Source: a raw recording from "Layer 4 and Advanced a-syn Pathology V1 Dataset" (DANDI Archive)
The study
Alpha-synuclein preformed fibrils, which seed Lewy-like aggregates, were injected into mouse primary visual cortex (V1), and neuronal calcium was imaged there in vivo, in layer 4 at 3-6 months after injection and in another mouse line at a later stage.

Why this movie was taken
It is one of many runs in the collection, some spontaneous and some with visual stimulation. This is a spontaneous run in live Scnn1a-Cre:GCaMP8s mouse 1778, 6 months after injection; the file does not say whether it received fibrils or was a control. Two-photon imaging of GCaMP8s, targeted mainly to layer 4 excitatory neurons, which brightens when they fire; aggregates are not labelled. Left: fluorescence, fixed contrast. Right: the same field as dF/F above each pixel's 30th percentile in this clip, 0% black to +128% white; fine speckle is noise, embossed edges are tissue motion. The clip is 59.6 s (raw frames 249-848 of 3000, 10 Hz), four raw frames averaged into each of 150, so about 0.4 s apart and faster changes are blurred. Frames were rigidly aligned (up to 5 px), downsized and smoothed; bleaching is uncorrected. Scale not recorded; orientation may be rotated or mirrored.

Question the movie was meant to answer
What spontaneous calcium activity, if any, do labelled V1 neurons show, in which cells and when?

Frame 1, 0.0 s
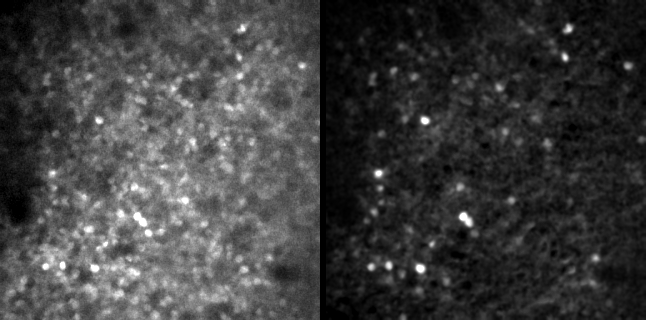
The tissue is primary visual cortex in a live mouse, where GCaMP8s is targeted mainly to the excitatory neurons of layer 4. These cells take thalamic input from the eye's pathway, excite one another locally and pass activity on to other layers, under inhibition from interneurons that are mostly unlabelled here. Spikes open voltage-gated calcium channels, calcium binds the sensor, and the soma brightens, then fades as calcium is cleared. With no stimulus presented, firing reflects ongoing thalamic and recurrent drive and the animal's behavioural state. The experiment asks how this activity looks six months after injection; without the treatment or labelled aggregates, nothing here can be assigned to pathology.

At the start the network is sparsely active. Roughly ten scattered somata stand well above their own baselines, including a touching pair in mid-field, while most of the densely packed labelled cells sit near theirs. The bright cell just beyond that pair shows only a weak dF/F rise, so its brightness is probably mostly high resting fluorescence, from sensor expression or basal calcium. The dark patches in the labelled tissue are probably blood vessels. One frame cannot tell whether the active cells are starting or ending their transients, or whether the pair fires together by connection or chance.

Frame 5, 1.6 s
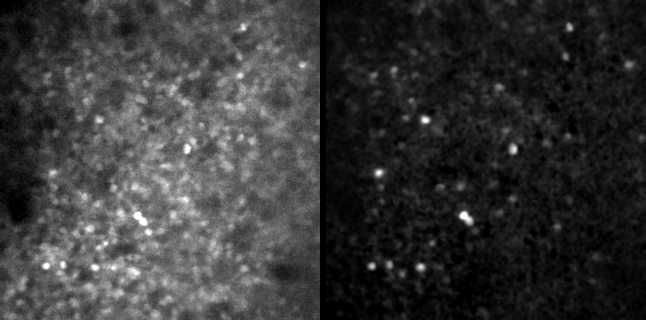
Most of the neurons active at the start are now winding down, and one new cell has fired, so activity is passing between individual cells rather than sweeping through the population. The upper cells, the row of three near the lower edge and several fainter cells are dimmer than before. This suggests their firing has slowed or stopped and calcium is being pumped out and buffered faster than it enters. Because the surrounding tissue dims slightly too, part of this could be less shared neuropil input or a small focus shift.

The two members of the touching pair begin to part: one holds its starting level, while the other has slipped from about 117% to 86% above baseline by 1.6 s. GCaMP8s usually decays within about a second after brief firing, so repeated spiking probably sustains the first and is easing in the second.

Up and to the right of the pair, a soma near baseline through 1.2 s is strongly bright at 1.6 s. That fast onset fits a spike burst, and its neighbours do not join it. Whether thalamic or local input triggered it cannot be told.

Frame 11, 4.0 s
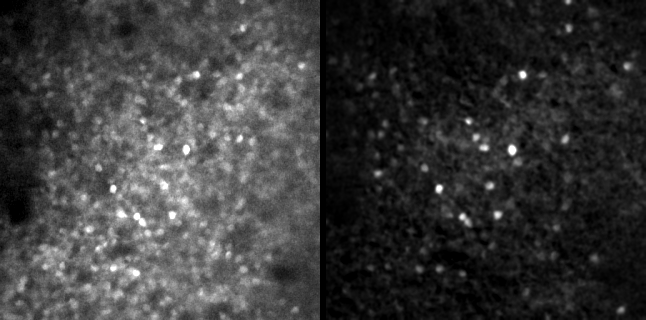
The active set of neurons has largely turned over: cells that led earlier are falling silent while a mostly different group in mid-field fires, and the number of active cells stays at about twenty. The upper-left cell and the lower row fade over about two seconds, while the left-edge cell weakens more slowly and is still clearly raised. The touching pair now dims too, suggesting that the spiking that sustained it is slowing.

New cells join one by one. A soma up and to the left of the pair brightens at 2.0 s. One beside the soma that fired at 1.6 s follows at 2.4 s, and an upper cell rises at 2.8 s, becoming strong by 3.2 s. Another, right of the pair, builds from 2.0 to 3.2 s. The 1.6 s soma stays bright and even strengthens, so it is probably firing repeatedly rather than decaying from one burst.

Three neighbours near that soma end up elevated together, which could reflect shared input or local excitation, but their staggered onsets and the intervening quiet cells argue against a population wave. Slight tissue motion may alter faint cells, but hardly explains these opposite, separately timed changes.

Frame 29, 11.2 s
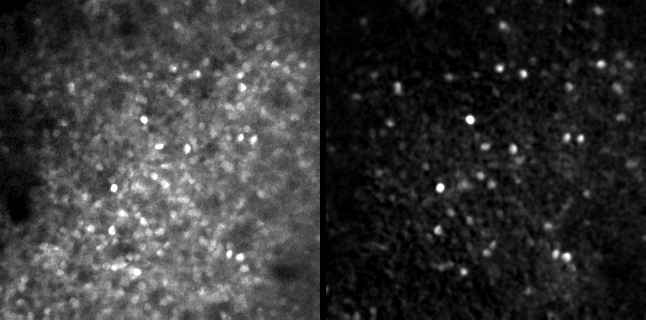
The network adds a wave of recruits on top of a mid-field group that mostly keeps firing, so more neurons are active together than at any time so far. The soma up and to the left of the touching pair stays strongly bright throughout, far longer than GCaMP8s decay after one burst, so it is probably spiking repeatedly. The 1.6 s soma holds until about 8.8 s, then weakens, as do some of its neighbours. The pair separates: both members fade by 5.6 s, then one fires again to near its starting level at 8.0-8.4 s while the other stays at half strength, so their activity is not locked together.

At 9.2 s about nineteen cells are active. By 9.6 s there are about thirty, spread over the upper left, the right and the lower right, and a mid-field soma that had been fading fires strongly again. The tissue between them brightens by only a few percent, so a focus change hardly explains it. A shared rise in thalamic drive or arousal could, but many cells stay quiet. Near the lower right, two neighbours peak in turn, one at 10.0 s and the other at 11.2 s. That fits local excitation or common input with different delays, and does not prove a connection.

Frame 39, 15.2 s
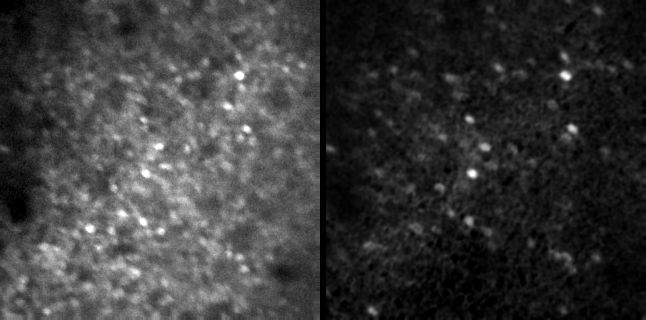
The network reaches its fullest activity at about 12 s, then loses half its active cells within a few seconds. As the lower-right neighbours fade, further cells join at 11.2-12.8 s, mostly on the left and in the lower field, and about thirty are active together. By 13.6-14.0 s about twenty remain, and by 14.4-15.2 s about a dozen. The two most active mid-field somata decline at different times: the lower one weakens by 13.2 s, while the upper one stays strong until then and fades afterwards.

New firing still starts cell by cell. On the right, a soma beside two fading neighbours is bright by 13.2 s and stays active. An upper-right cell becomes strong at 14.0-14.4 s, and a central soma, faint at 14.0 s, is strongly active by 15.2 s. These staggered onsets fit shifting excitation and inhibition among individual cells better than a travelling wave.

The whole field dims by about 4% at 14.4 s, slightly more in the lower tissue. That could mean less shared neuropil input, but somata also smear by 15.2 s, so motion or a focus shift probably contributes and exaggerates the quieting.

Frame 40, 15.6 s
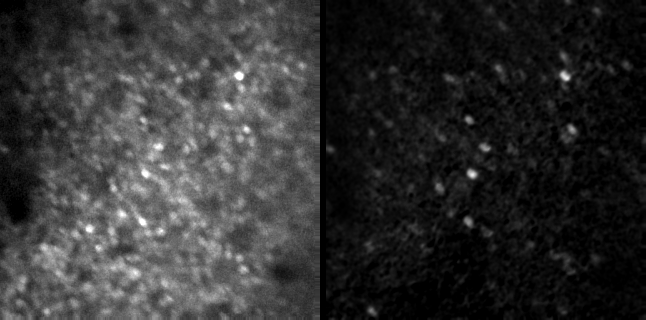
The same small set of neurons remains active and no clear new cell joins, so the network is continuing to quiet rather than switching to another group. The central soma is still the strongest in mid-field and the upper-right cell also stays bright. Their signal outlasts this 0.4 s step, but that could be either continued spiking or calcium not yet cleared from the last burst.

The right-hand soma loses more signal than its faint neighbour, which fits its own firing tapering off. The cell down and to the left of the central soma holds or slightly gains while most others dim, but its outline changes too, so a new burst is not certain.

The tissue between somata also dims across nearly the whole field. Less synchronous input to dendrites and axons in the neuropil could do this, but so could a small focus shift, so the general fading cannot be read as every neuron falling silent.

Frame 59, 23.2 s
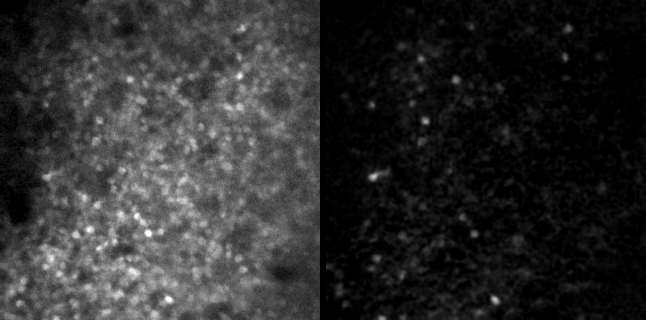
The central group finishes its firing episode and activity moves to the upper left, the left edge, the upper right and the lower edge. The mid-field somata weaken together by 16.8 s but are still faintly raised at 18.0 s. This slow fade suggests dwindling spiking rather than clearance after one burst.

From 18.4 to 20.8 s, small clusters of upper-left neighbours rise modestly and a file of three upper-right somata is bright, while the surrounding tissue lifts by about a tenth, which fits shared input to neuropil and somata. Two of the upper-left cells build from 19-20 s and peak at about 22 s, when several lower cells have joined; most are fading at 23.2 s. Several of these neurons, including the left-edge, upper-left and upper-right cells, were also active in the first second, more than chance would give. The same ensemble therefore seems to be recruited twice, by common drive or by preferred connections, while most cells stay quiet.

By the dark vessel-like area, an elongated signal is bright from 18.4 s. At 21.2 s its left part rises sharply as its right part declines, so it is probably two touching neurons firing separately, not one soma with its process.

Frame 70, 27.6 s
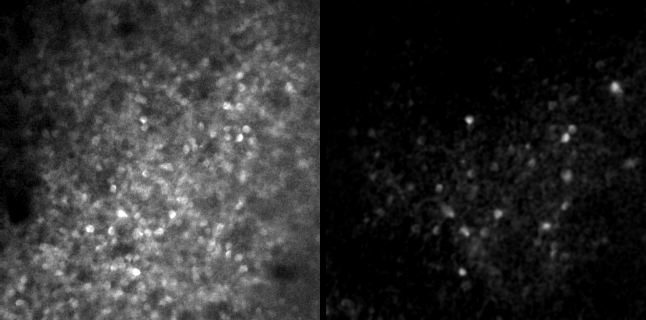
The network falls nearly quiet, then about ten neurons fire within a single 0.4 s step. The upper-left somata have mostly faded by 24.0 s. The two touching cells by the vessel fade by about 24-25 s, so the drive that sustained them has probably ended.

Near the lower edge, one soma brightens at 23.6-24.8 s and its neighbour takes over at 25.6 s, while a central soma fires only around 25.2-26.0 s. An upper-right cell climbs from 25.6 s and remains raised, probably through repeated spiking.

At 27.2 s almost no cell is active; at 27.6 s about ten scattered cells are bright, including a touching pair on the right. These are not newcomers. The cells that switch on were all strongly active at some point in the first 17 s and had been near baseline since about 20 s, so the network seems to re-ignite part of an earlier ensemble. Preferred recurrent connections or a shared thalamic input could do this. The tissue between cells lifts too, by about 7-15% across the field, and a focus or motion change probably deepened the preceding dip and exaggerates the rebound. The selective brightening of the same somata nevertheless suggests real firing.

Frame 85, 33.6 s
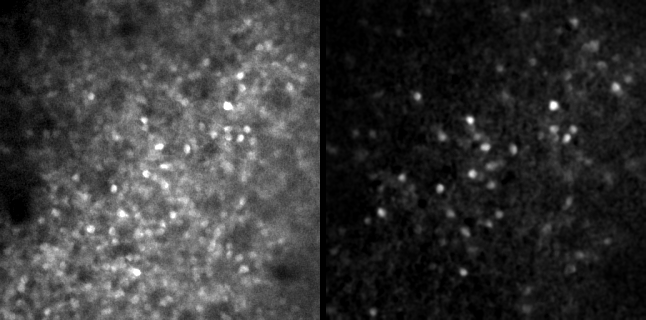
The network keeps a few neurons firing after the shared burst, then recruits more in two steps. The right-hand touching pair grows stronger until about 29.6 s, its weaker upper member catching up, and both stay bright until 31.6 s before weakening. These closely matched rises and falls fit common input or mutual excitation, though signal mixing between touching cells could add to the match. The soma above them is faint at 28.8 s but strong from about 31.2 s onward, outlasting the pair, so repeated spiking probably sustains it independently. A lower-central soma peaks by 29.6 s and then tapers off.

At 31.2-31.6 s the active cells rise from about five to fifteen, with most of the newcomers in the left and lower field, while the tissue between cells brightens by 11-17%. This fits a second brief shared drive. By 32.8 s several cells below the long-active upper-central soma have joined. One is strongly bright by 33.6 s, along with an upper-left cell that was previously quiet. Several of these mid-field cells also fired in the first 16 s, so the earlier ensemble is being filled in. Their clustering suggests local recurrent excitation or shared thalamic input, but the staggered onsets argue against a single synchronous volley. The field-wide dip at 30.4 s probably reflects focus or motion, or less neuropil input, since the strongest somata persist through it.

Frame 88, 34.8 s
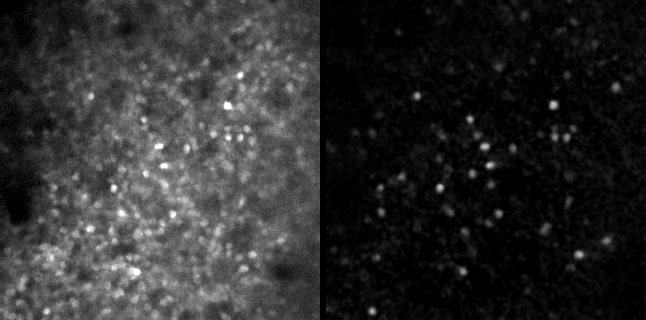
The mid-field group reaches its largest size at about 34.4 s and then begins to wind down, while individual neighbours take over from one another and firing spreads to the lower right. The long-active upper-central soma dims gradually over more than a second, suggesting that its repeated spiking is slowing. In the right-hand cluster, below the strong soma that outlasted the touching pair, one cell fades from its peak at 33.6 s as the one directly beneath climbs to its own peak at 34.4 s. Both are visible together at 34.0 s, so this is a real exchange between two cells rather than tissue shift.

In mid-field, a soma only moderately raised at 33.6 s is strongly active by 34.4 s, as the cell below and to its left weakens. Near the lower right, three separated cells rise from 34.0 s, and one is clearly bright by 34.4 s; a lower-edge soma also brightens by 34.0 s. Their similar timing could reflect weak common drive. By 34.8 s about a third of the active cells have dropped out. The tissue between somata dims by 3-10%, from less neuropil input or a focus change, which may exaggerate the fading.

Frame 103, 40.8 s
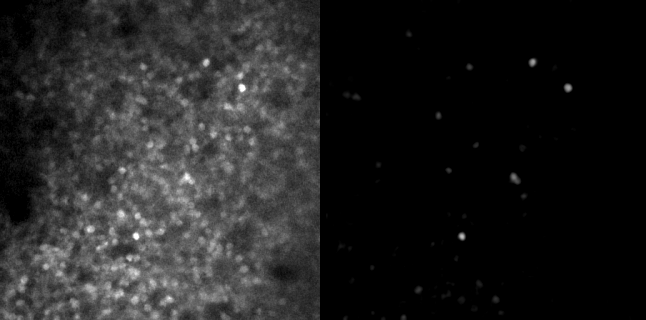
The network drops the mid-field group and concentrates its activity in a few strongly firing neurons. Most of that group has weakened by 36.0 s, when a soma next to one of the fading cells is intensely bright. It stays so at 36.8 s and declines over the next three seconds or so, too slowly for one brief burst, so its spiking probably tapers off. Two close neighbours are only weakly raised. Several other scattered cells, mostly toward the lower edge, fire briefly at 35.6-36.4 s.

The last of the earlier ensemble falls silent by 37.6 s, and the network stays nearly quiet until 38.4 s. Two separated upper-right somata are strongly active by 38.8 s and still bright at 40.8 s. A touching mid-field pair, or one irregular cell, builds from 38.8 to 40.0 s, while a lower soma goes from faint to intense. This is a different set of neurons from the one that has just stopped. Overlapping episodes in distant cells could reflect shared drive, but their different build-ups and the many quiet neighbours suggest selective recruitment.

The neuropil lifts at 36.0-36.8 s and dims at 37.6 and 40.8 s. Tissue motion or focus change probably contributes, so the final quieting is likely exaggerated.

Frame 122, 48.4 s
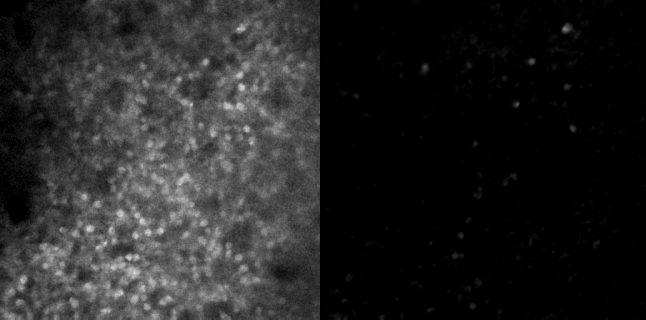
The network builds the episode that began at 38.8 s into a sustained shared one of about nine to thirteen cells, then falls nearly quiet. The two upper-right somata, the lower soma and the mid-field pair all stay bright until 46.0 s, about seven seconds in all and far outlasting GCaMP8s decay, so repeated spiking probably sustains them. The episode is smaller and shorter than the activity of the first 14 s, when twenty to thirty cells were active. The brightness of these cells at 42.0 s supports the earlier suspicion that the dip at 40.8 s was exaggerated.

Other cells join around this core at different times. A soma above and left of the pair is strong from 42.0 to 46.0 s, while one farther up and left peaks at 42.0 s and fades by about 44.4 s, as two upper-central cells stay bright. The lower soma's right-hand neighbour peaks near 44.8 s. On the right, one member of the touching pair that fired together at 27.6 s builds to 45.6 s without its partner, so the two are not obligatorily coupled. The neuropil is lifted meanwhile, suggesting prolonged thalamic or recurrent drive, perhaps with arousal, that recruits cells selectively.

By 46.8-47.2 s nearly all of them dim together and the tissue between them darkens by 11-21%, which fits withdrawal of that drive. Distorted soma outlines at 48.4 s suggest motion or a focus shift contributes, so the newly raised cell at the upper right is only probably firing.

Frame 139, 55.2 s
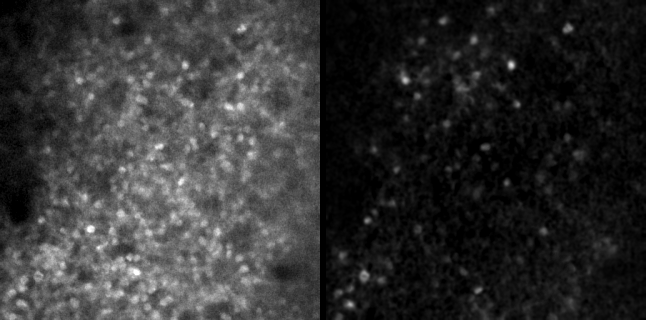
The network restarts from its quiet state with a few neurons firing in long, separate episodes, not another broad shared one. A mid-field soma becomes bright by 49.6 s, dips, rises again at 51.6 s and weakens after 52.8 s, so repeated spiking probably sustains it. The upper-right cell, doubtful at 48.4 s, is strong at 49.6 s and still raised at 55.2 s, which makes real firing more likely.

Two upper-left neighbours are raised from 50.8 s to the end. The upper one is stronger, and both dim somewhat at 54.0 s, which fits common input with unequal drive. An upper-central soma, near baseline at 52.8 s, fires abruptly at 53.2-53.6 s, is the brightest cell there and is still strong at 55.2 s, while most cells around it rise only weakly.

The neuropil lifts three times in different places: by about a quarter in the upper left at 49.6 and 55.2 s, and by about an eighth in the lower tissue at 52.4 s, when the upper left barely changes. These regional differences suggest local shared input rather than one change in focus. A lower-left cell with a ring-shaped cytoplasmic signal peaks at 50.4 s, and its neighbours are modestly raised afterwards; a slow focus shift could contribute to this.

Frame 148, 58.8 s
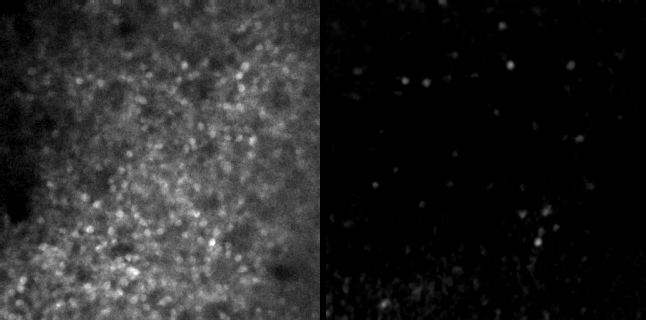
The network quiets again, then a small local group fires in the lower right. The upper-left soma fires hardest from 56.0 to 56.8 s and then fades over about two seconds, while its right-hand neighbour rises more weakly and later, reaching about three quarters of its level at 57.6 s; the two look equal only as both fade at 58.8 s. This staggered pairing fits shared input or local excitation. The upper-central soma stays active throughout at roughly half its earlier peak, probably through repeated spiking. Elsewhere episodes are shorter: a right-hand soma and a lower-left ring-shaped cell peak at 55.6-56.0 s, and a mid-field soma peaks at 56.8 s; all have weakened by 57.6 s.

By 58.8 s, four or five close neighbours in the lower right are raised, one strongly, where only a diffuse lift was visible at 58.4 s. A separate upper-right soma also appears. The clustering suggests local recurrent or shared thalamic drive. Because the tissue blurs at 58.4 s and neuropil dims broadly, motion or a focus shift probably exaggerates the quieting and leaves the cluster's exact onset uncertain.

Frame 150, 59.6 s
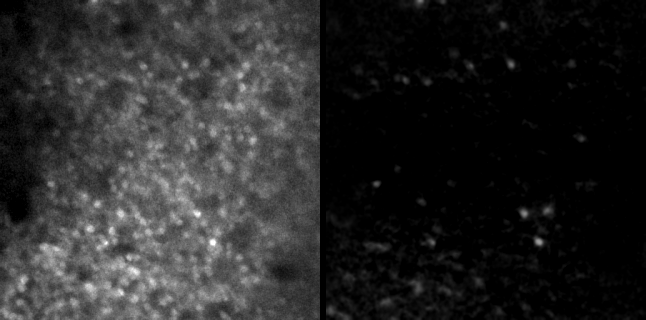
The lower-right group keeps firing but narrows to three neurons as the rest of the network stays quiet. Its strongest soma remains bright throughout. The cell above and to its left, only weakly raised at 58.8 s, is strong by 59.2 s and holds, so it probably fired a further burst just after its neighbour. The third stays moderately raised, while the weaker members fade. This staggered, local recruitment again fits recurrent excitation or shared thalamic input, without proving a connection.

The upper-left pair and the upper-central soma dim, so their long episodes are probably ending. The separate upper-right soma has mostly faded by 59.2 s, consistent with a short burst. A lower-central soma appears at 59.2 s and persists, probably a new, modest response. The lower tissue becomes streaked and cell outlines smear at 59.6 s, so motion probably adds to the dimming and to the diffuse lift there.

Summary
Layer 4 excitatory neurons in V1 combine thalamic input with local excitation, restrained by inhibition. Their spikes admit calcium, which GCaMP8s reports. Without a stimulus, firing passed among changing groups of neurons. About twenty cells were active in the first seconds, and a mid-field group had largely replaced the first set by 4.0 s. More joined abruptly at 9.6 s, giving the largest activity of the clip, about thirty cells at 10-12 s. Activity thinned from about 14 s, then shifted toward the upper left, upper right and lower edge at 20-22 s. After a near-silent period, about ten cells switched on within one step at 27.6 s; more joined at 31.2 s, and a mid-field cluster followed at 32.8-34.4 s. A different, smaller set of about ten cells fired together from 38.8 s to about 47 s. A few neurons then fired in long, separate episodes, and a small lower-right group was active at the end. Shared drive, probably thalamic, recurrent or arousal-related, seems to recruit cells selectively; no wave crossed the field.

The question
The movie answers it well for which cells and roughly when. Many labelled neurons show spontaneous calcium activity: compact somata brighten at different times while neighbours stay quiet, some for 10-14 s. The counts are of cells raised by at least 45%, so weaker cells are missed. Exact spike timing and connections cannot be read at 0.4 s sampling. Quiet periods are less certain, because motion or focus shifts contribute, notably at 48.4 and 59.6 s. The field dims by about 10-15% in steps, mostly between 15 and 27 s, rather than as smooth bleaching. More cells were active in the first 14 s than later even after local background is subtracted, so that decline is probably partly real. The movie cannot show any fibril effect. After striatal fibril injection, layer 2/3 neurons of somatosensory cortex were more active and more synchronous [PMC8643497], but one mouse of unknown treatment cannot test that here.

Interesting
1. Ensembles seem to recur. Six of the ten cells active at 20-23 s were also active in the first second, where chance predicts about two. All nine cells that switched on at 27.6 s had fired strongly in the first 17 s and been near baseline at 20-25 s. The 39-46 s set shares almost none of these cells. Recurring spontaneous ensembles are known in layer 2/3 of mouse visual cortex [PMC8376248]. Resting cell outlines and dark holes stay the same throughout, so a change of focal plane is an unlikely cause. Confidence is fairly good within this minute; tracking cells through all 3000 frames would test it.

2. Several neurons stay bright for seconds, and close neighbours often start in turn, as at 33.6-34.4 and 58.8-59.2 s. The right-hand touching pair fired together at 27.6 s, but one fired alone near 45.6 s, so its coupling is not fixed. This could mean persistent recurrent drive or shared input. Arousal is also possible, though locomotion hardly changed V1 excitatory neurons in layer 2/3 in darkness, with layer 4 reported as similar [PMC5030095]. Faster imaging with running and pupil records, then single-cell optogenetic stimulation, could separate these explanations.

3. A lower-left soma is bright in raw fluorescence all through the clip but rises by at most about half, briefly near 7 s. It may express more sensor or have high resting calcium, possibly from stress. Confidence in the high brightness is good, but low for its cause. Lifetime calcium imaging and later staining for phosphorylated alpha-synuclein could test this.

